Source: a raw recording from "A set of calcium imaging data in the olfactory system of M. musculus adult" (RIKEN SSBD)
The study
In vivo two-photon GCaMP imaging of olfactory sensory neurons, their axon terminals in glomeruli, and mitral/tufted cells. The collection compares activity during nasal airflow and during odors at several dilutions; narrow strips were scanned at about 28 Hz to follow single sniff cycles.

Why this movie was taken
It is one odor trial, benzaldehyde 1:100 (inferred from the file label), in a living tracheotomized mouse with artificial sniffing, one cycle per 0.6 s (inferred). GCaMP3 reports calcium in mitral/tufted cells, inferred to be dendrites in glomeruli. Exposure lasts 12 s; onset was not recorded and is put at about 55 s from sampled trials of the series. Both panels show the same 417 x 24 µm strip, 0.66 µm per displayed pixel. Top: fluorescence, lightly smoothed. Bottom: dF/F against the 48-53 s mean, 4 µm blur: black no change, red +30%, yellow +80%, white +150% or more, blue -25%, cyan -50%. 267 frames, 0.105 s apart, each the mean of 3 scans, cover 48.0-75.9 s of an 81 s recording. No motion or bleaching correction; detector offset not subtracted.

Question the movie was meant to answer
Does mitral/tufted cell calcium change around the odor exposure, and if so where, when, in which direction, and with what relation to the sniff cycle?

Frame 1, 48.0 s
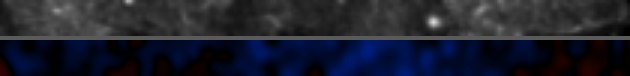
The apical tufts of mitral and tufted cells, the output neurons of the olfactory bulb, probably fill this strip as patches of fine, tangled neuropil. In each glomerulus such tufts receive glutamate from sensory axons that share one odorant receptor, while periglomerular and short-axon cells inhibit both the axon terminals and the tufts. An odor can therefore excite the output cells of one glomerulus and suppress those of its neighbours. Nasal airflow alone can also drive them, because many sensory neurons respond to mechanical pressure as well as odorants, and the artificial sniff delivers both every 0.6 s. GCaMP3 reports the resulting calcium entry, through voltage-gated channels and NMDA receptors, but its slow decay will blur successive sniffs together.

The network is now in its pre-odor, airflow-driven state, about 7 s before the estimated onset. Calcium sits slightly below the baseline mean across much of the strip, most clearly in a broad middle stretch, with only faint patches above it. This could be a trough between sniffs, though one frame cannot separate that from noise or slow drift. The compact bright profile, roughly 10 µm across, is probably a small soma or thick dendrite; its brightness alone does not show high activity, since indicator content also sets it.

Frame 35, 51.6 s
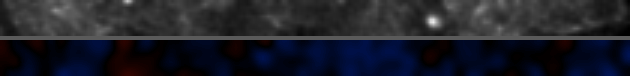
The output-cell tufts are being driven by airflow alone, before any odor: their calcium rises and falls once per 0.6 s artificial sniff. The far glomerulus, at the end of the strip farthest from the bright profile, and the middle stretch peak within about 0.1 s of each other near 48.4, 48.9, 49.6, 50.2, 50.7 and 51.4 s. The neuropil beyond the profile follows the same clock more weakly. The swings are small, usually a few percent and at most about 13% above baseline, and 51.6 s falls in a trough. The likely cause is a volley of glutamate from mechanosensitive sensory axons on each airflow pulse; in other work, sensory terminals and output cells also lock to sniffing without an added odor (PMC7378796).

The glomeruli share the rhythm but not its strength. At 50.7-50.8 s the middle stretch gains about 13% and the far glomerulus about 8%, while the neuropil beyond the profile reaches only about 2% and then dips to 10% below baseline at 51.1 s. They therefore probably receive partly independent input. The bright profile barely follows the cycle, so tissue movement is an unlikely cause.

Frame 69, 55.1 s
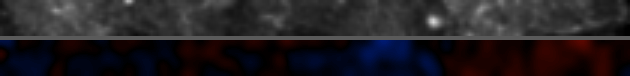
The output-cell tufts still follow airflow, with calcium peaks every 0.6 s near 52.0, 52.5, 53.1, 53.8, 54.4 and 55.0 s. No odor response is visible by 55.1 s, about when exposure is estimated to begin, because the peaks stay within about 13% of baseline and no region holds a gain.

The size of each peak changes from sniff to sniff and from one glomerulus to the next. At 52.5-52.6 s the middle stretch and the neuropil beyond the profile rise together by about 10-12%, while the far glomerulus barely responds. One sniff later, at 53.1 s, the far glomerulus and the neuropil beyond the profile gain about 11-13%, but the middle stretch reaches only about 1%. A common airflow clock with glomerulus-specific gain explains this best: sensory input or local inhibition probably varies from sniff to sniff. In the mean rhythm the far glomerulus leads the neuropil beyond the profile by roughly 0.03 s, less than one frame, so this lead exists without odor.

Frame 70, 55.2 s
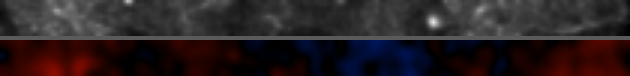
Tufts at the end of the strip farthest from the bright compact profile have just gained calcium, going from near or slightly below baseline to roughly 15-20% above it within about 0.1 s. The rise is strongest over some 50 µm, about the width of a small glomerulus, and the same neuropil brightens in raw fluorescence. So fast an onset fits a synchronous burst: sensory axons release glutamate together, the tufts depolarize, and calcium enters through voltage-gated channels and NMDA receptors.

Meanwhile the middle stretch stays below baseline, and the neuropil just beyond the bright profile falls back toward it while its far end stays raised. The response is therefore local, which argues against a brightness change across the whole strip.

This could be the first odor-laden sniff reaching a benzaldehyde-sensitive glomerulus, since exposure is estimated to begin about now. But the rise is no larger than the earlier airflow-period fluctuations, so only persistence or growth over the next sniffs would separate odor drive from another spontaneous or airflow-driven burst.

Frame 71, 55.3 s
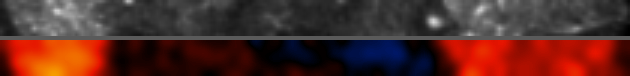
Tufts of two separate output-cell groups are now strongly excited within about 0.1 s, the first change clearly beyond the earlier 10-13% airflow peaks. At the end farthest from the bright profile, calcium climbs to roughly 45-60% above baseline over some 65 µm. Neuropil beyond the profile jumps to about 25-35% over more than 100 µm. The second group follows the first by about 0.05 s, less than one frame. Nearly the same lead was present in the airflow rhythm, so it is probably a standing property of these glomeruli, such as input strength or where their sensory neurons sit in the nose, and not a new effect of odor. In other work, glomeruli that respond more strongly also respond earlier in the sniff (PMC12236928).

The sharp borders suggest whole glomeruli switching on as their sensory axons release glutamate together. The bright profile itself barely changes, and the middle stretch stays about 5-10% below baseline, no deeper than its earlier troughs, so fresh lateral inhibition is not shown. Timing and size make the first odor-laden sniff the likeliest cause, and the three repeat trials switch on in the same places within about 0.2 s of this moment. A focus shift would hardly produce such patchy gains.

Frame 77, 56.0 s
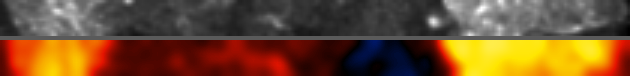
Both excited glomeruli have now fired twice, with calcium rises about one 0.6 s sniff apart, which supports the earlier guess of odor arriving with each inhalation. The glomerulus farthest from the bright profile peaks near 60-70% above baseline at 55.4-55.6 s, sags to about 40-45% and rises again by 56.0 s. The one beyond the profile peaks at about 70-75%, falls only to about 55-60%, then jumps to 80-90%, overtaking the first. Probably each inhalation brings a fresh volley of glutamate from the sensory axons, and calcium and GCaMP3 clear too slowly between volleys, so the second response builds on the first.

Between them, fine processes near the center of the strip rise more slowly to about 20-30% by 55.7-55.8 s, with weaker gains around them. This could be weak or delayed input, though scattered light or a focus shift may contribute. The neuropil just before the bright profile, which followed airflow before odor, stays about 5-10% below baseline and shows no rise when its sniff peak was due at about 55.6 s. It also missed a sniff at 53.1 s, so one silent cycle does not yet show added inhibition.

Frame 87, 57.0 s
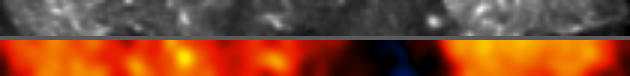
Both strongly driven glomeruli are now following the sniffs, firing again about 0.6 s after their last peak. Beyond the bright profile, tuft calcium peaks at roughly 95% above baseline at 56.1 s, falls to about 60% by 56.5 s, returns to a similar peak at 56.7 s and is down again at 57.0 s. The far glomerulus cycles a little less deeply, reaching about 80% at 56.7 s. Each inhalation probably renews glutamate release, and calcium stays raised between them. The glomerulus beyond the profile no longer builds, so its drive may be levelling off.

The dendrites beside the far glomerulus instead ramp up. One fine process, about 50 µm from it, climbs from about 20% to 70-80%, still rising at 57.0 s while both glomeruli fall. That makes scattered light unlikely; slower recruitment of weaker-input dendrites fits better.

The low zone just before the profile has lost its rhythm: it stays within a few percent of baseline at 56.1 and 56.7 s, when its airflow peaks were due, as it did at 55.6 s. Lateral inhibition recruited by the driven glomeruli may be cancelling its airflow drive, although its calcium has not fallen below earlier troughs.

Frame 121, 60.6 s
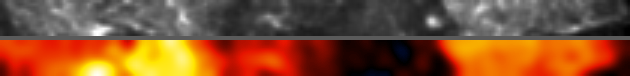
The output cells have gone from a shared onset to diverging time courses, while every sniff still drives them. Beyond the bright profile, tuft calcium swings between peaks of about 85-93% and troughs of about 45-55% above baseline, easing slowly. The far glomerulus sags more, its peaks falling from about 80% to 60% and its troughs from about 45% to 35%. Receptor adaptation or inhibition of axon terminals could explain the decline.

The adjoining fine processes pass 100% by about 58-59 s and now fill a fairly sharp patch about 60 µm wide, probably a separate glomerulus or a distinct set of dendrites. Beside it a compact soma or thick dendrite exceeds 100% by 57.8 s and nears 150%. Slow recruitment could reflect summing NMDA currents and glutamate released by the tufts themselves. The patch also cycles by about 20 percentage points, but half a sniff out of step: it dips whenever its neighbours peak. Inhibition arriving from the neighbours on each sniff could do this, and so could input delayed by about 0.3 s; a focus shift could not readily keep this timing.

The low zone before the profile stays almost flat near baseline, with none of its former sniff peaks. This looks like suppression of airflow-driven bursts, seen as lost rhythm more than as a lower level.

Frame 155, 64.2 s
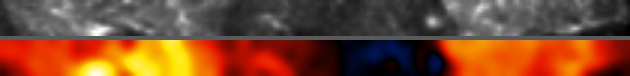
The odor response is now a sniff-by-sniff plateau, about 9 s after it began: each inhalation still adds calcium, and none of the excited regions returns to rest between sniffs. The glomerulus beyond the bright profile eases, with peaks near 80% falling to about 72% and troughs from about 47% to 35% above baseline. The far glomerulus keeps cycling between about 30-35% and 55-63%. Adaptation and inhibition have reduced the response without ending it; repeated glutamate release, perhaps with slow NMDA currents, probably sustains it.

The slowly recruited patch cycles between about 70% and 90-95%, still peaking as its neighbours trough, and the neighbouring soma or thick dendrite stays near 130-150%. So regular an opposition over six sniffs fits phasic lateral inhibition or a fixed half-sniff delay, and this movie cannot separate them. The weakly driven processes near the center of the strip slowly lose part of their gain.

The low zone before the profile sits a few percent below baseline and remains silent at the sniff frequency. Its mean level is little lower than before odor, but the airflow bursts that used to lift it are absent, which supports odor-evoked suppression there. Bleaching or focus drift would not selectively erase a rhythm.

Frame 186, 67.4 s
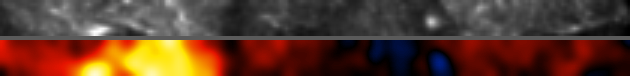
The output cells driven most strongly at onset have just lost their odor input. The glomerulus beyond the bright profile had been easing, its peaks near 60-65% and its troughs down to about 27-30% above baseline, but it answered every sniff through 67.0 s. That was its twentieth peak since onset, which at one per 0.6 s matches a 12 s exposure. The next rise then fails to come: by 67.4 s its tufts are at about 12%, well below the earlier troughs, and the far glomerulus has dropped from about 53% to 24%. Probably odor-driven glutamate release stopped, leaving calcium pumps to clear the load. Dendrites dim in place, so a focus shift is unlikely.

The slowly recruited patch does the opposite. It sagged gradually and hit a low of about 50% at 67.0 s, during its neighbours' last peak, then rebounds to about 83% by 67.4 s and widens. It usually rises at this phase, but the gain now slightly exceeds its recent peaks. Loss of lateral inhibition from the neighbours, or self-sustaining glutamate and NMDA currents, could explain this.

The low zone stays a few percent below baseline and without sniff peaks up to odor loss, so its suppression lasted through the exposure. It has not yet rebounded.

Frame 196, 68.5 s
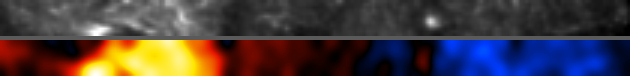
The glomerulus beyond the bright profile has not just lost its odor drive but fallen below its pre-odor state. Its tuft calcium passes baseline at 67.6 s, slows, and reaches about 15-18% below by 68.1-68.5 s, with no sniff-locked rebound. These tufts therefore probably carried tonic, airflow-driven calcium before odor, and that drive is now reduced. Adapted sensory neurons, lingering inhibition of axon terminals or tufts, or calcium-activated potassium currents could all do this. Bleaching or a focus shift fits poorly with so fast a drop that stops at a border, while the bright profile stays sharp.

Airflow itself has not stopped. The far glomerulus falls to about 10% above baseline, rises to about 21% at 68.2 s and falls again, a swing like its pre-odor airflow cycle. The loss of rhythm beyond the profile is therefore local to that glomerulus.

The slowly recruited patch overshoots, reaching about 105% at 67.7 and 68.2 s, above any of its odor-period peaks, and its soma or thick dendrite stays near 140-150%. All three repeat trials show the same jump at odor loss. Release from the neighbours' inhibition fits a rise that starts when they fall silent; self-sustained excitation or continued input remains possible.

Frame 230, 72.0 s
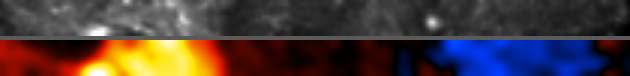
The output cells have settled into different after-states that outlast the odor by several seconds. In the glomerulus beyond the bright profile, tuft calcium bottoms about 25% below baseline near 69.3 s and edges back to about 13-19% below by 72.0 s. A faint ripple of a few percent returns in its farther half from 70.8 s, one peak per sniff but about 0.2 s later in the cycle than before odor. Airflow drive is probably returning weakly. So long a deficit fits adapted sensory neurons or continuing inhibition better than brief potassium currents alone; in other work, longer odor exposure leaves sensory neurons less responsive for minutes (PMC4585128).

The far glomerulus follows every sniff, swinging between about 9% and 16-23% above baseline, as strongly as before odor but from a raised floor. Adaptation, if it is the cause beyond the profile, must therefore differ between glomeruli.

The slowly recruited patch eases from about 105% to 80-90%, and its soma or thick dendrite stays near 150%. GCaMP3 decay alone should not last over 4 s, so calcium entry probably continues, through self-sustained excitation or residual odor. In the low zone before the profile, small sniff-timed rises reappear, reaching about 8% at 71.8 s, so its suppression seems to be lifting.

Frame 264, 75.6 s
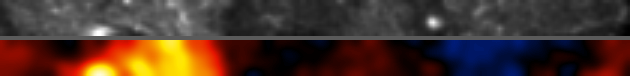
The low zone before the bright profile, silent during odor, is bursting again: its tufts peak about 12% above baseline at 72.4 s, 21% at 73.5 s, 19% at 74.8 s and 14% at 75.4 s, all on the old airflow beat with some sniffs missed. These are its largest rises in the recording, locally above 30% at 73.5 s. Airflow drive has therefore escaped the odor-period suppression, and similar bursts return after odor in all three repeat trials. Rebound excitability could enlarge them; in other work, odor-inhibited neurons beside glomeruli resumed firing quickly, some above their earlier rate (PMC3578271).

The suppressed glomerulus beyond the profile recovers one sniff at a time. In its farther half successive peaks climb from about 11% below baseline at 72.6 s to baseline at 75.6 s, and the nearer half goes from about 20% to 7% below. This reversal argues against bleaching. Sensory neurons recovering from adaptation, or fading inhibition of axon terminals and tufts, would both return airflow drive like this.

The slowly recruited patch eases to about 65-70% above baseline on average, and its soma or thick dendrite stays near 140-150%. Because recovery proceeds while this patch remains active, inhibition from it is a less likely main cause of the deficit.

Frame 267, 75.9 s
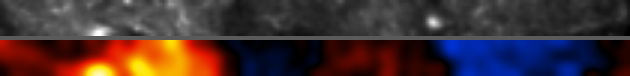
The suppressed glomerulus beyond the bright profile is between sniffs again: its tufts slide over three successive frames from about 7% to 14% below baseline in the nearer half, and from baseline to about 9% below farther out. This is probably calcium clearing after the airflow-driven volley that peaked at 75.6 s. Peaks have come every 0.6 s in this glomerulus, so a sniff trough explains the fall better than a spontaneous burst or a fresh loss of drive. The fall is somewhat deeper than the last few, which fits a stronger volley, although no later cycle is recorded.

The far glomerulus and the low zone before the profile turn upward in the last frames, to about 12% and 9% above baseline, while the glomerulus beyond the profile is still falling. Sniff drive has thus returned there with a delay relative to the others, unlike the near-synchronous airflow rhythm before odor. Opposite directions at the same moment also rule out a uniform brightness loss.

The slowly recruited patch eases to about 55% above baseline on average, with its core higher, and the soma or thick dendrite stays near 140-150%. The patch's excitation therefore outlasts the recording, although it is fading.

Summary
Mitral and tufted cells receive glutamate from sensory axons in glomeruli, where local interneurons restrain both; GCaMP3 reports the resulting calcium entry. From 48 to 55.1 s their presumed dendritic tufts rose and fell every 0.6 s by up to about 13%, following airflow alone. At 55.2-55.3 s the glomerulus farthest from the bright profile and the one beyond that profile switched on about 0.05 s apart, probably with the first odor-laden sniff. They answered every sniff until 67.0 s, about 20 peaks, reaching about 80% and 95% above baseline early and then easing. A patch beside the far glomerulus ramped up to about 90% by 59.4 s and then cycled half a sniff out of step with them, while its neighbouring soma or thick dendrite neared 150%. The low zone before the profile lost its airflow rhythm throughout the response. After 67.0 s both early glomeruli fell sharply, probably as odor drive ended, and the patch jumped to about 105%. The glomerulus beyond the profile sank about 25% below baseline and recovered sniff by sniff; the low zone burst again by up to 21%; the patch was still about 55% up at 75.9 s.

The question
Yes for change, place, direction and rhythm; partly for cause. 55.2 s shows the onset, 60.6 s three excited regions, 68.5 s the undershoot beside persistent excitation, and 73.5 s the burst in the low zone. Tufts follow the 0.6 s sniff before, during and after odor: the two early glomeruli in near synchrony, the patch in opposition, and the glomerulus beyond the profile with a returning ripple about 0.2 s later than before odor. Suppression during odor appears in the low zone as loss of its sniff-timed rises, with little fall in mean level. The three repeat trials show the same pattern, so it is reproducible, and its 12 s length matches the exposure. No odor-free control or recorded onset is available, and no sniff signal gives absolute phase. Uncorrected detector offset makes the percentages approximate.

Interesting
1. The slowly recruited patch dips whenever its neighbours peak, jumps when they fall silent, and stays excited more than 8 s after odor loss. Lateral inhibition on each sniff, released at odor end, would explain the first two; a half-sniff input delay could also give the opposition. Self-sustained glutamate and NMDA currents, or residual odor, could sustain it. The timing is clear, the mechanism is not. Sensory-axon imaging, a photoionization detector and NMDA- and GABA-receptor block would help.

2. The glomerulus beyond the profile falls below its pre-odor level for about 8 s and loses its sniff rhythm for about 3 s, while the far glomerulus keeps its own. Airflow therefore continues, and the loss is local: glomerulus-specific sensory adaptation or lingering inhibition. I am sure of the undershoot, not of the mechanism. Imaging its sensory terminals and blocking GABA-B receptors would test these.

3. The low zone is an airflow-driven region that odor silences. Its sniff-timed swing falls from about 4% to under 1% during odor and returns afterward, with similar loss and return in all four trials. Inhibition from driven glomeruli is the likeliest cause, but reduced sensory input is not excluded. Imaging its sensory axons, and comparing odor dilutions with odor-free airflow, would separate the two.

